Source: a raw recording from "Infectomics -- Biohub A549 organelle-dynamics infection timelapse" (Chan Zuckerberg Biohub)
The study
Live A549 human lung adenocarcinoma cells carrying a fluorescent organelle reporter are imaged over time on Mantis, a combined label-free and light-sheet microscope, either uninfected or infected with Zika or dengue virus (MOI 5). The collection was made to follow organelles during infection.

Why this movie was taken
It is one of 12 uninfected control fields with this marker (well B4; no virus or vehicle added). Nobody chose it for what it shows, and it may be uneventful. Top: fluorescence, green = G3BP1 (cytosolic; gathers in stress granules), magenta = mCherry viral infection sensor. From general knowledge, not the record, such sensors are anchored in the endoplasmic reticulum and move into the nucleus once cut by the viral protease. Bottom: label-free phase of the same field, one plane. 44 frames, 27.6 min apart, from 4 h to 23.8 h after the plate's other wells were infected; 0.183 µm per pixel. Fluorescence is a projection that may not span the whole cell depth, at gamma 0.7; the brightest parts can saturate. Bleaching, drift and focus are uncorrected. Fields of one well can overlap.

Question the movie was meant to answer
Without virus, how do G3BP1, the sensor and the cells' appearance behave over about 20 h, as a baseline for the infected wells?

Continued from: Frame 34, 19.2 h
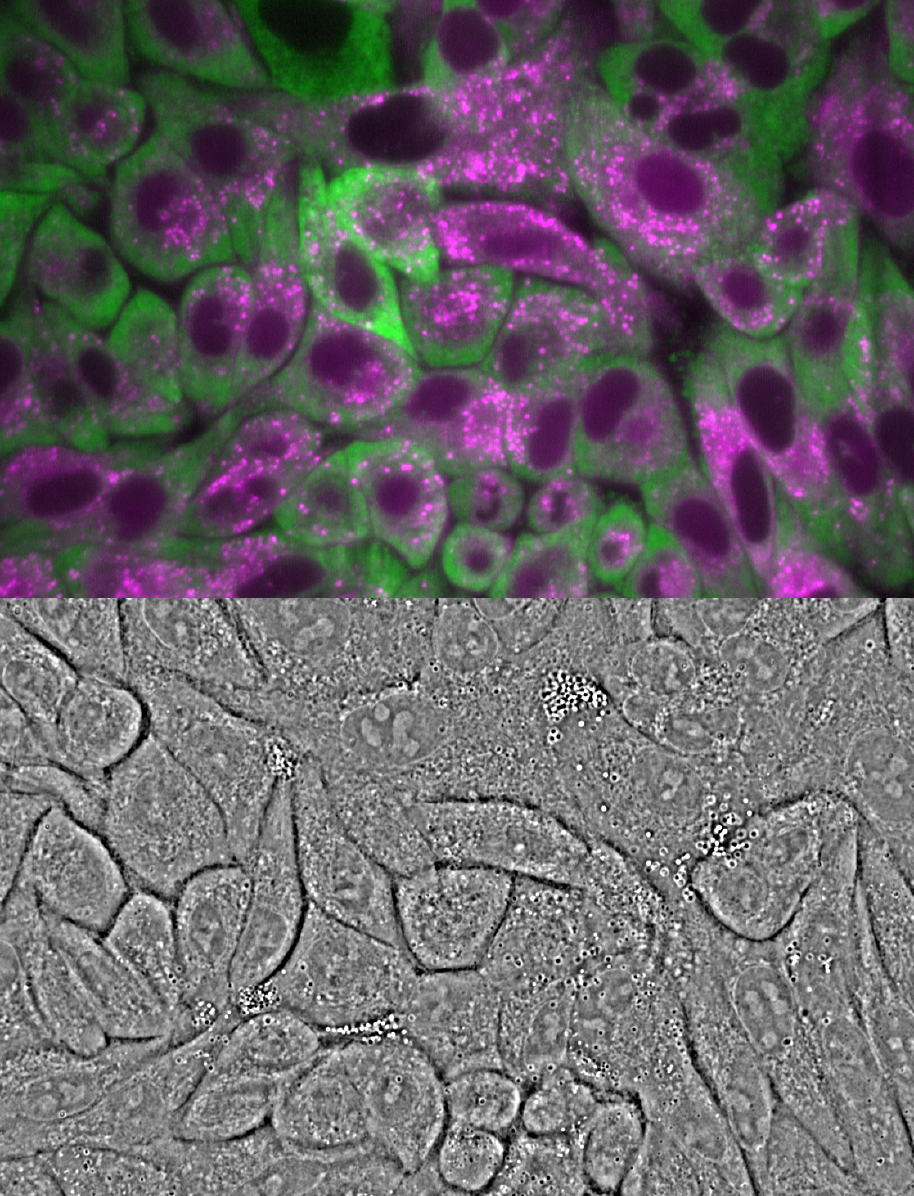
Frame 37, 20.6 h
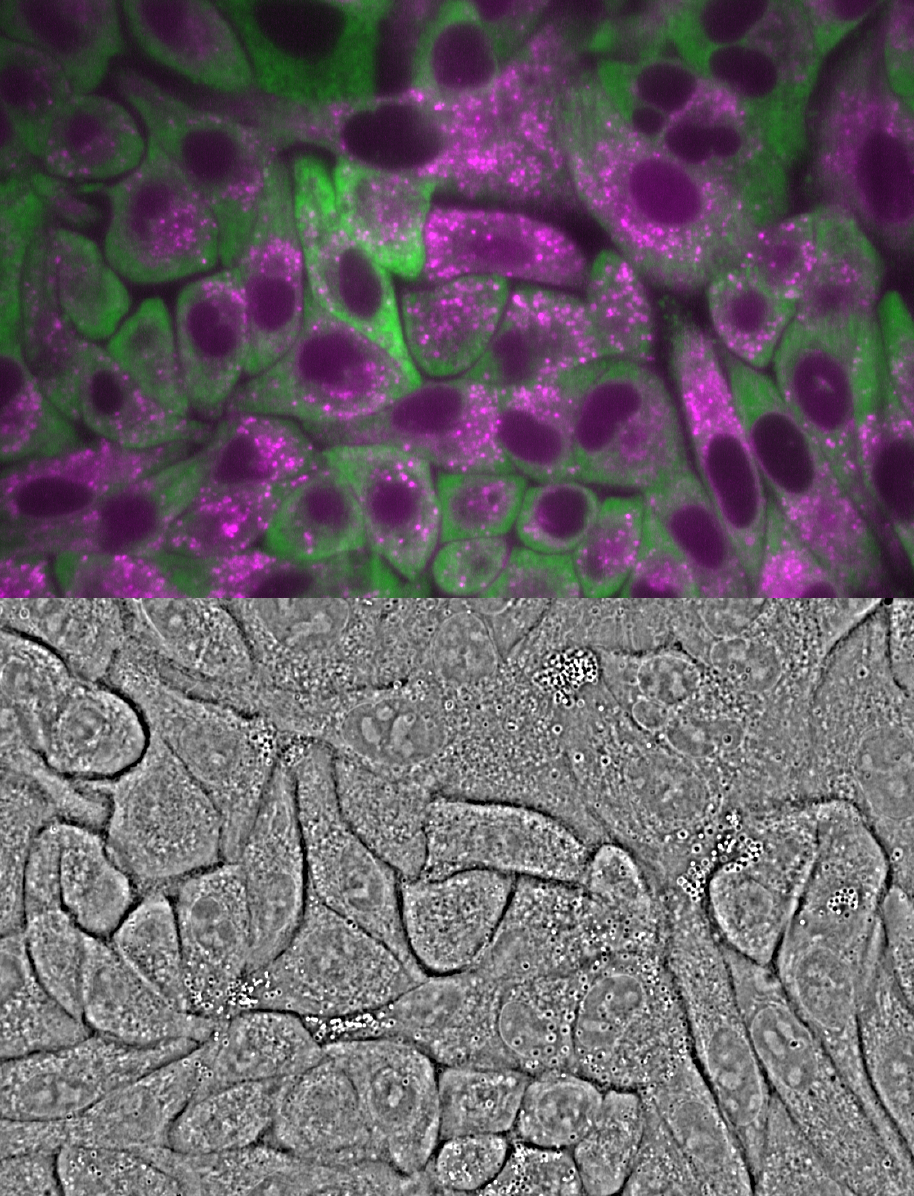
The newest daughters are re-entering interphase and rejoining the sheet, with no further division completed. In the pair born at 19.2 h from the lens-shaped cell, the compact areas without G3BP1 grow by 19.7 h. One becomes a large round nucleus by 20.1 h, consistent with chromatin decondensation and import, while sensor bodies obscure most of its sister's. Both cells flatten and turn polygonal against each other, probably as adhesion returns. The nuclear area of the oval daughter beside them becomes clearer too, as that division also resolves.

The G3BP1-rich daughter stays spread without dividing, so my suggestion of mitotic entry is unlikely given how fast mitosis runs here.

A crescent-shaped cell shortens mostly by 19.7 h, exposing a small neighbour at its trailing end. Beside the gap, the lower of the mirror-image daughters, now spindle-shaped, extends a sensor-rich tip into the opening, probably by migration. The G3BP1 specks in the gap are probably fragments or thin protrusions, not stress granules; none form elsewhere. One nucleus contains a small sensor streak that has persisted since at least 13.2 h. An envelope fold would explain such stability without general nuclear entry.

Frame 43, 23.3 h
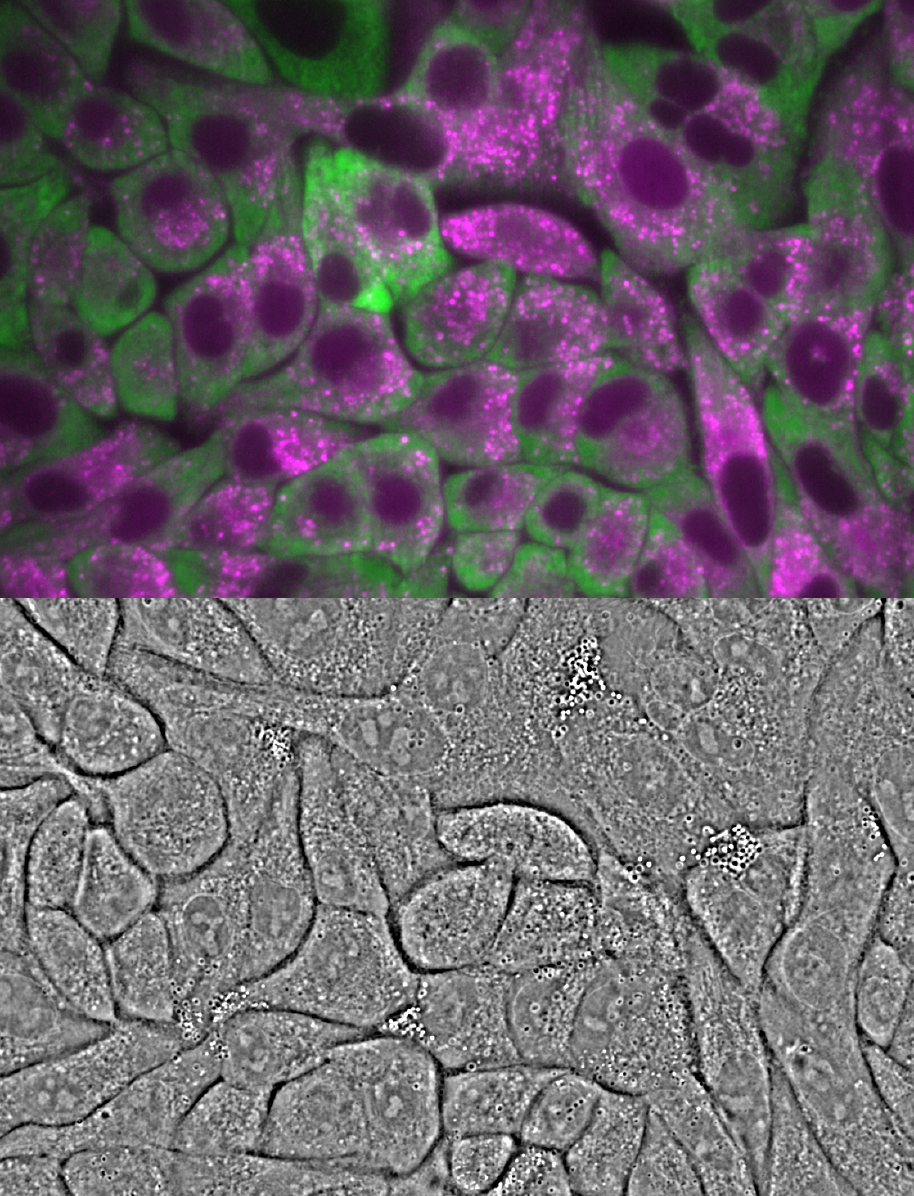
The lower G3BP1-rich daughter draws back its long trailing tip, mostly between 20.6 and 21.5 h, and its nucleus then looks smaller and rounder. Its brightest G3BP1 ends up as a smooth triangular patch, probably cytoplasm gathered in the retracting end rather than a stress granule. Its sister stays spread, and a lobed nuclear area becomes clear by 23.3 h.

The newest pair continues back into interphase: by 22.0 h the sister whose nucleus was hidden shows a clear nuclear area beside its sensor cluster. At the right edge another cell divides. It has a large intact nucleus at 21.0 h; at 21.5 h it is round, with no nuclear boundary and sensor bodies on both sides of a small irregular centre without G3BP1, probably aligned chromosomes. By 22.0 h a smaller oval cell has a crescent-shaped nuclear area returning, and a rough body below it is probably its sister. The oval cell's nucleus is compact and clear by 22.9 h.

Beside the gap, the curved, sensor-rich cell tapers as its blunt end pulls in between 22.9 and 23.3 h; its nucleus is obscured, so mitotic entry is unproven. The intranuclear sensor spot persists without filling that nucleus, favouring an envelope fold over cleavage. The multinucleated cell survives, and no convincing stress granules form.

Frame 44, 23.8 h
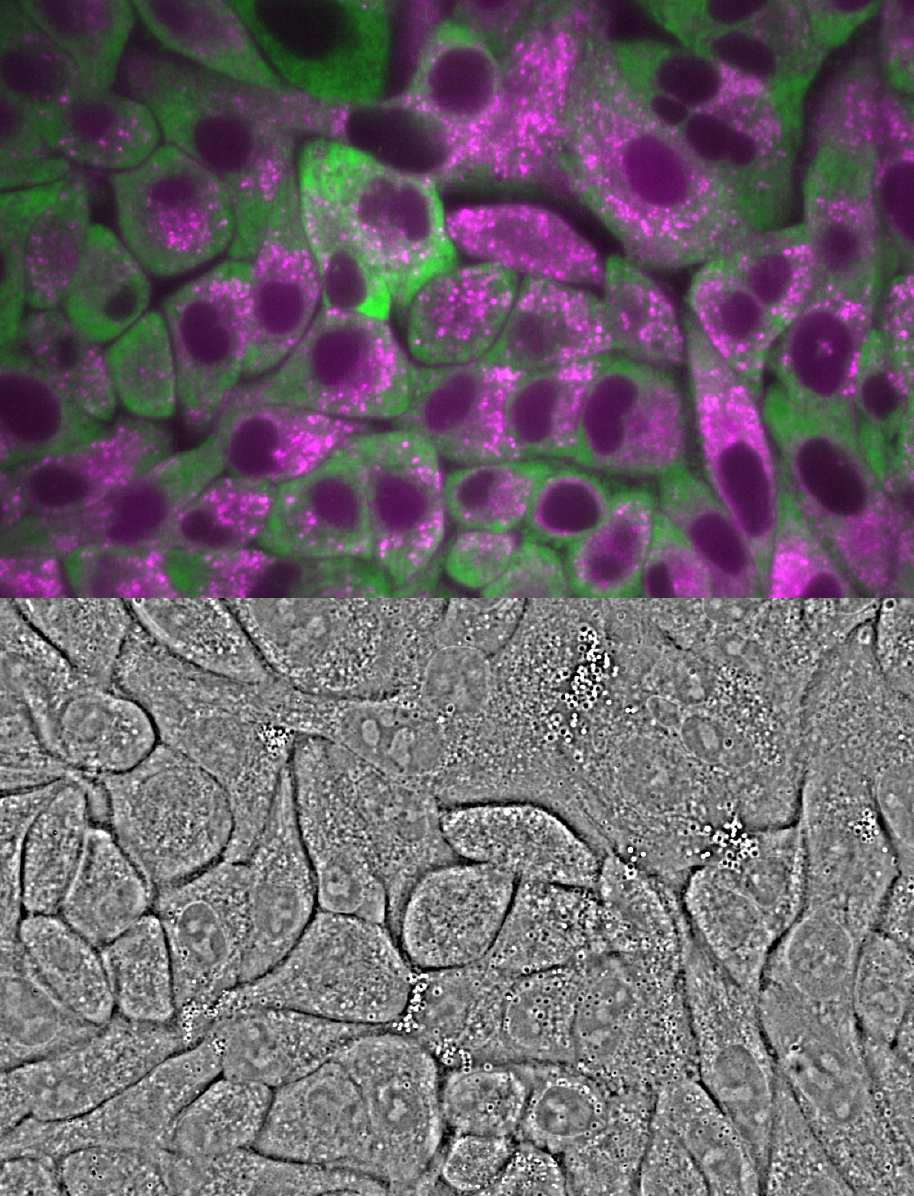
The sheet ends the recording in interphase-like remodelling, with no new division evident. Beside the gap, the sensor-rich cell stays elongated and its blunt end now broadens toward a neighbour, so its tapering was more likely migration or contraction than mitotic entry.

Among the small cells near the lower edge, one nucleus looks about twice as large within half an hour (43 to 82 µm²), with a rim of sensor around it. The rim suggests sensor in the ER and nuclear envelope. The same nucleus looked equally large at 22.0 h and then smaller, so a shifting sampled depth or changes in flattening explain the size better than growth. A small cell in the left cluster similarly regains a nuclear area without having rounded. A bean-shaped nucleus turns more upright, its hollow still facing the sensor-rich cytoplasm, perhaps where the centrosome lies.

The multinucleated cell and the intranuclear sensor spot persist. Over about 20 h without virus, this field shows repeated division, nuclear distortion and transient sensor mixing, but no convincing stress granules or lasting general nuclear shift of sensor.

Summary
Without virus, these A549 cells kept dividing, moving and respreading, and neither reporter showed a lasting alarm. G3BP1 stayed dispersed in the cytoplasm from 4.0 to 23.8 h, as expected when little untranslated mRNA is available to condense with it. The sensor was brightest in cytoplasmic bodies, probably lysosomes or autophagic bodies, over a larger diffuse cytoplasmic pool. Nuclear signal held at about 0.6–0.7 of the surrounding cytoplasm throughout.

Mitosis caused the largest changes. Cells rounded and lost their nuclear boundary, so the reporters mixed. Daughters then regained nuclei that excluded G3BP1, probably as envelopes re-formed and import resumed. About a dozen cells divided into two, in nearly every part of the recording (5.8–8.6, 9.1–11.4, 12.3–15.5, 16.4–19.2 and 21.0–22.4 h), most within two or three frames. A cell with a lobed or double nucleus rounded by 10.4 h and divided abnormally, and a product with four nuclear areas survived to the end. Several suspected mitotic entries proved to be only shape changes.

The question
The movie answers this well for one field: both reporters have a stable baseline, interrupted by mitosis. G3BP1 forms no convincing stress granules (4.0, 8.6, 13.2, 18.3, 23.8 h), although granules shorter-lived than the 27.6 min interval, or outside the imaged depth, could be missed. The sensor shows no lasting, general nuclear shift, and a second field of the same well, which may overlap, gives the same nuclear ratio. Reporter mixing (6.3, 10.9, 18.7, 21.5 h), blebbing (10.9, 14.1, 18.7 h) and paired or multiple nuclei (from 4.5 h) also arise without virus. Infection scoring should therefore demand sustained nuclear sensor in interphase cells. No stressed or infected cells appear here, but in two dengue fields of this experiment the typical nuclear sensor signal exceeds twice that of the cytoplasm by 23.3 h, and one also gains compact G3BP1 spots. Their absence here is thus informative. A similar ER-anchored sensor also stayed out of nuclei in mock-infected U2OS cells and moved from about 8 h after dengue infection (PMC9640912).

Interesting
1. The multinucleated cell persists for about 12 h (11.8–23.8 h). Its parent may have had extra centrosomes and divided on a multipolar spindle, as tetraploid cells can elsewhere (PMC3208627). Persistence is well supported, the mechanism only moderately. Frequent imaging of labelled chromatin and centrosomes, with longer tracking, would test the origin and whether it can divide again.

2. The sensor forms discrete bodies holding about a fifth of its cytoplasmic signal. Cells without the sensor, in another well, are almost blank in this channel, so the bodies are not autofluorescence. ER turnover could deliver mCherry to lysosomes, where it resists degradation; aggregates are an alternative. The puncta are certain, their identity is not. LAMP1 and ER markers, plus autophagy or ER-phagy inhibition, would distinguish these.

3. Sensor bodies lie at both ends of an anaphase cell (13.2 h), then stay on the far sides of the daughters' nuclei until loosening by about 16.4 h. Dynein may hold them near centrosomes, so division would help share them out. Bodies still attached to ER could instead follow the ER, which gathers at spindle poles without dynein in fly spermatocytes (PMC6713755). The pattern is clear in this one pair, the mechanism tentative. Centrosome labelling with acute dynein inhibition after anaphase would test it.

